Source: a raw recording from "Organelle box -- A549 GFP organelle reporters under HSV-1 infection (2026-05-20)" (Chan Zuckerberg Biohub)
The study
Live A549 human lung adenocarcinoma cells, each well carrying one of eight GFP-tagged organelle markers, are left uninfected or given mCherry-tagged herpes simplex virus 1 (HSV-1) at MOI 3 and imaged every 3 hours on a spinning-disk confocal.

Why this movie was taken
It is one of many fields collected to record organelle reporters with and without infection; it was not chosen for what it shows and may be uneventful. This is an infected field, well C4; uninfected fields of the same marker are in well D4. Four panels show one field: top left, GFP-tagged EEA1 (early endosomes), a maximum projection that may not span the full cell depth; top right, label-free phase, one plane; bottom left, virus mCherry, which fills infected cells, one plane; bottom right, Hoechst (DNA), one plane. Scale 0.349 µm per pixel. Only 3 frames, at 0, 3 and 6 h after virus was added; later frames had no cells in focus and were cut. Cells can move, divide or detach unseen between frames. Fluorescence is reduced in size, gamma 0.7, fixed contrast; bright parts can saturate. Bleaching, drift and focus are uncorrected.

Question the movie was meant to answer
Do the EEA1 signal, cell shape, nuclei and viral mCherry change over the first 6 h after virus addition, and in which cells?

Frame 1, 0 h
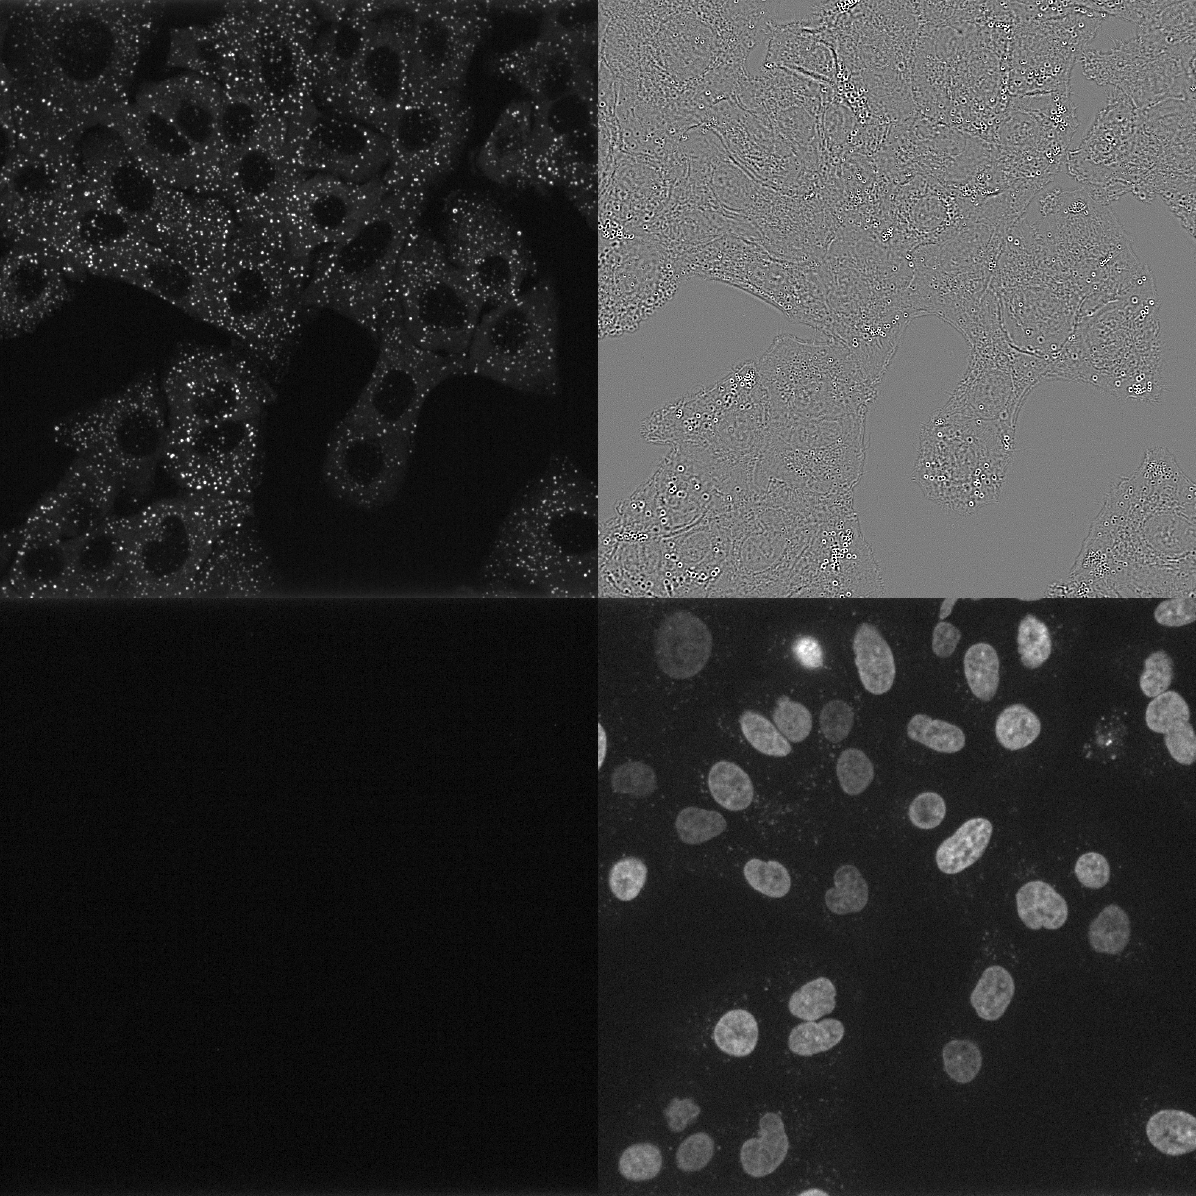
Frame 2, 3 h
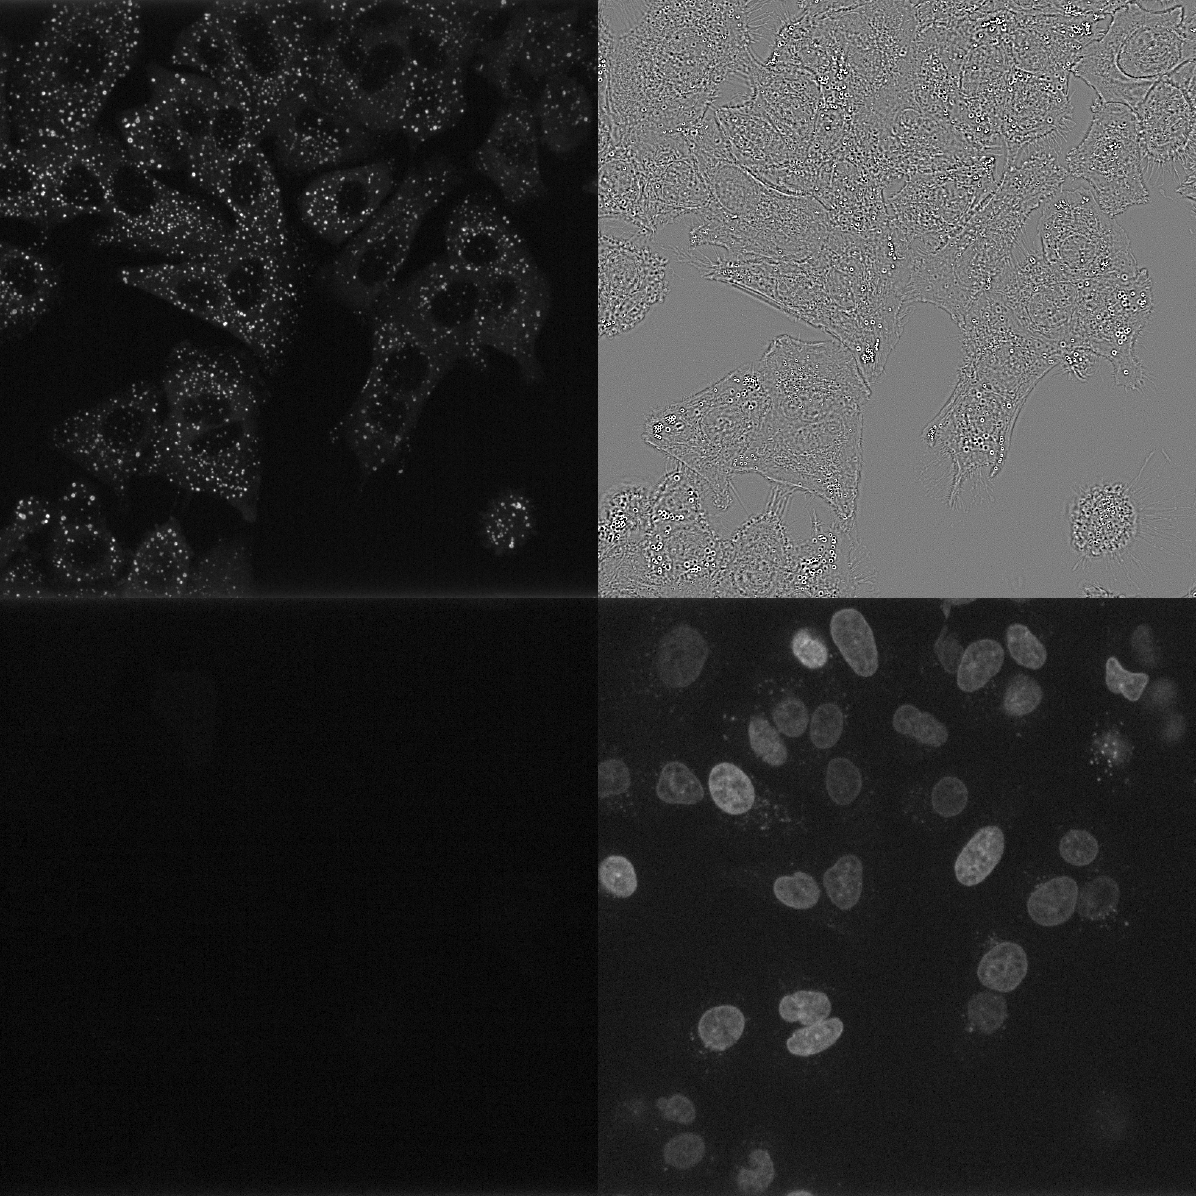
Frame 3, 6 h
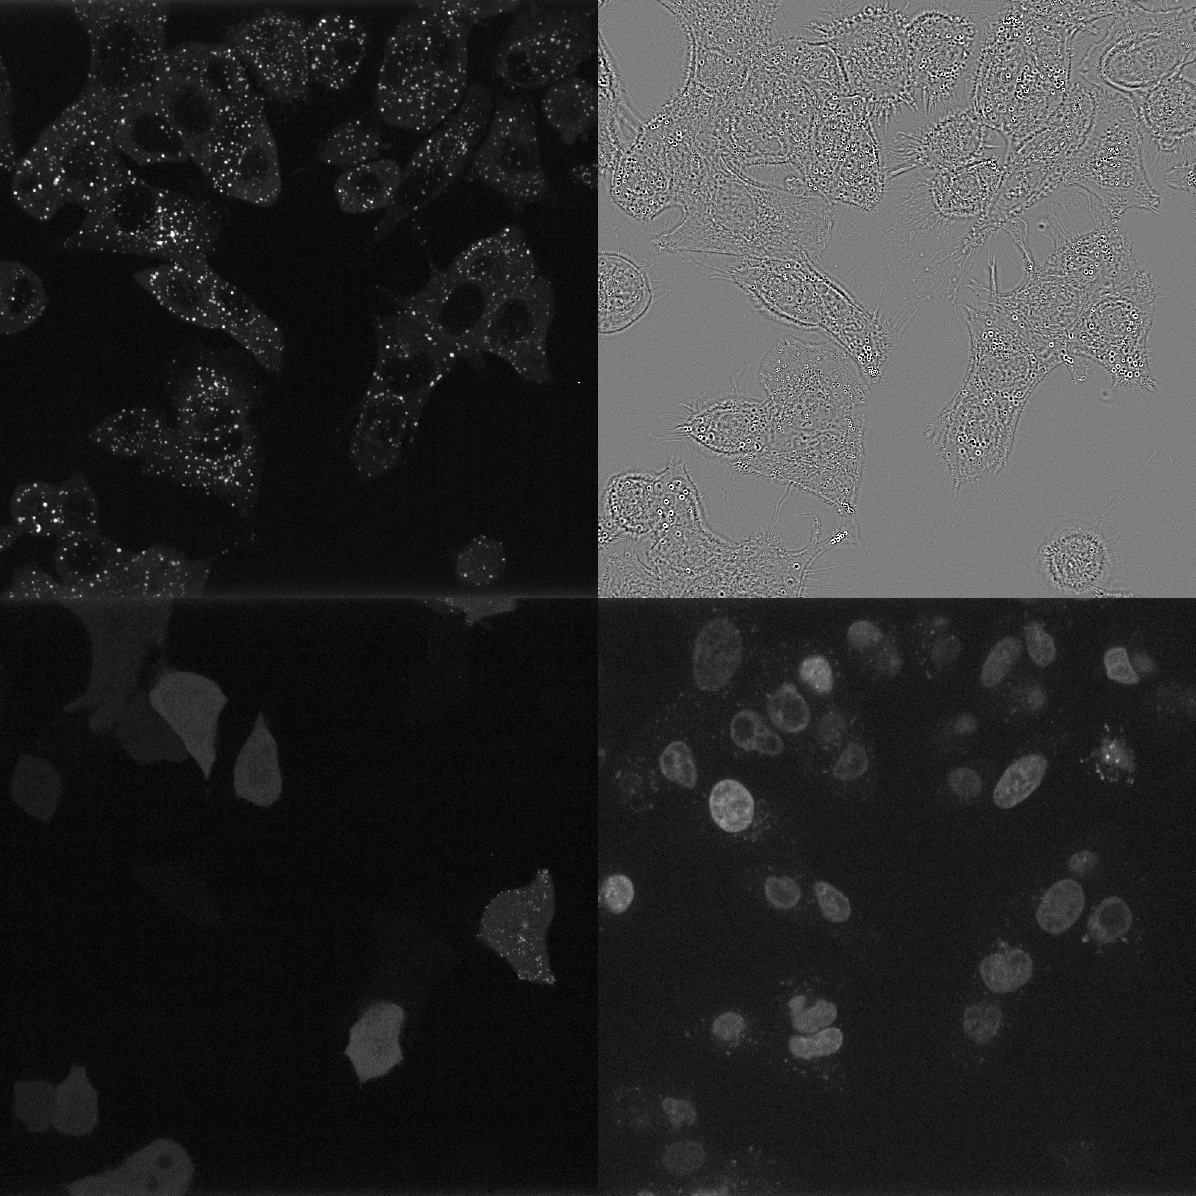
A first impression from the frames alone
Cells retract before mCherry is readily detectable, including cells still mCherry-negative at 6 h. Seen: edges pull in and gaps open by 3 h, when mCherry is only a faint haze in about four cells. At 6 h some of the most strongly retracted cells, with radial fringes of fibres, have no clear mCherry. The earlier notes measured cover falling from about 78% to 69% to 60%, while uninfected D4 fields held or rose. Known: HSV-1 virions carry tegument proteins that act before new viral gene expression, and infected cells eventually round up. Inference: virion components, undetected immediate-early infection, paracrine signals or inoculum medium could weaken adhesion in cells the reporter calls negative. Only one well per condition was compared.

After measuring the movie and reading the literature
Cells pull in before virus reporter is visible
In one well given fluorescent herpes virus, lung cells drew in and gaps opened within 6 hours, and some drawn-in cells still showed no red viral reporter, probably because the reporter appears late rather than because the cells were uninfected.

The tests that would settle the cause cannot be run: there is no mock inoculum, inactivated virus, infection stain or replicate well, and the main movie stops at 6 h.

Seen: in the HSV-1 well A549 cells draw in, gaps open and retraction fibres appear in label-free phase. By 6 h cover is below 0 h in 4 of 4 infected fields, by GFP and by phase; it rises in 2 of 2 uninfected fields at the thresholds used. At 3 h GFP falls in 4 of 4 but phase in only 2 of 4, the other two having soft 0 h frames. Some alternative thresholds give small falls in single uninfected fields, and nuclear counts drop in two infected fields, so the size of the effect is less certain than its direction. The GFP projection may not span the cells, but phase shows the same gaps.

At 3 h mCherry is clear in one cell of the main field. At 6 h, of 12 cells chosen by eye, 7 are dark, 1 borderline and 4 weakly positive; 6 of the 7 dark cells look retracted. Two of the reader's three examples need changing: the isolated lower-right cell is weakly positive at 6 h, and the paired-nuclei cell is dark but broad. mCherry is one plane, so a rounded cell's signal could be missed.

A sister field shows what dark cells tend to become. Positive cell area there goes from 28% at 6 h to 74% at 9 h and 92% at 12 h, the later figures inflated by glow. Of 5 followed positions dark at 6 h, 3 are positive by 12 h and 4 by 21 h, though the fourth may be another cell. One, a lobe, stays near background and seems to pull in at 18 h while dark; it counts against the simple reading. Only one of the five is a plainly rounded cell that surely converts.

Inferred: most dark retracted cells at 6 h are infected with a late reporter. An inoculum effect or bystander signals remain possible. Nothing identifies the mechanism.

In print, label-free work puts HSV-1 effects at 8-10 h in HeLa; reporter onset is known to vary, with 45% of exposed fibroblasts ICP4-negative at 5 h; rounding through weakened adhesion is known, although wild-type fibroblasts kept focal adhesions at 8 h. What is left as new is timing in one A549 well. The practical point is narrow: in this well, mCherry-negative at 6 h does not establish uninfected.

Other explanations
1. Inoculum, medium or well effect: about 15%. For: one well per condition, no mock inoculum recorded, starts at virus addition. Against: grows from 3 to 6 h and varies between neighbours by eye; D4 fields spread. These do not exclude it.
2. Bystander or paracrine retraction: about 10%. For: 6 dark, retracted-looking cells in C4_1, and one C4_14 lobe that seems to retract while dark. Against: 74% of C4_14 cell area is positive by 9 h, so few lasting negatives; later secondary infection could mimic this.
3. Focus, bleaching, threshold or projection: about 5% for the whole effect. For: GFP and Hoechst dim, 0 h is soft in two fields, nuclear counts fall in two. Against: gaps and retraction fibres are visible in label-free phase.
4. mCherry missed because it is one plane in taller rounded cells: may explain some negatives; compatible with the best explanation and not separable.
5. Virion proteins acting before new viral gene expression: a possible mechanism, not distinguishable here.

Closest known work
Nearest: PMC6249643 (opened in passages), label-free imaging of HSV-1-GFP in HeLa at MOI 10, cytopathic effect from 8-10 h. Same: shape change followed without label. Differs: sampled at 0 then 8 h on, no shape-to-reporter alignment.
PMC6570482 (opened): HSV-1 ICP4-YFP in fibroblasts; onset varies, 45% ICP4-negative at 5 h although the vast majority of exposed cells carried viral transcripts. Its authors read those cells as abortively infected, not merely late. No retraction measured.
PMC5215335 (opened): pUL7-pUL51 at focal adhesions; mutants round faster than wild type. At 8 h wild-type cells still had many focal adhesions, which is against strong adhesion loss by 3-6 h in that cell type.
PMC10385634 (opened): ICP4, Rap1b and cytoskeleton in corneal cells; Rap1b raised by 6 h; no live retraction.
PMC10374626 (opened): single-cell HSV-1 states, some A549; p-ERK rise in uninfected HeLa neighbours, so bystander signalling exists. Fixed cells.
PMC2882321 (abstract only): ICP0 dismantles microtubules.
Left as new: only the timing of A549 retraction relative to this mCherry reporter, in one well.

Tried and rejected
Phase cover alone: debris, fibres and 0 h defocus distort it (C4_14 rises again after 9 h). GFP threshold 11 sits in background (cover near 1). Threshold 13 also catches background and falls in D4_7; reported above. Adaptive GFP threshold is unreliable in the nearly full D4_3. Hoechst chromatin as an infection mark: many rounded cells' nuclei are out of plane. Shrinkage against mCherry per cell: not done, because cells touch and frames are 3 h apart. Earlier draft reading of the dark C4_14 lobe as evidence against a well-wide effect was dropped.

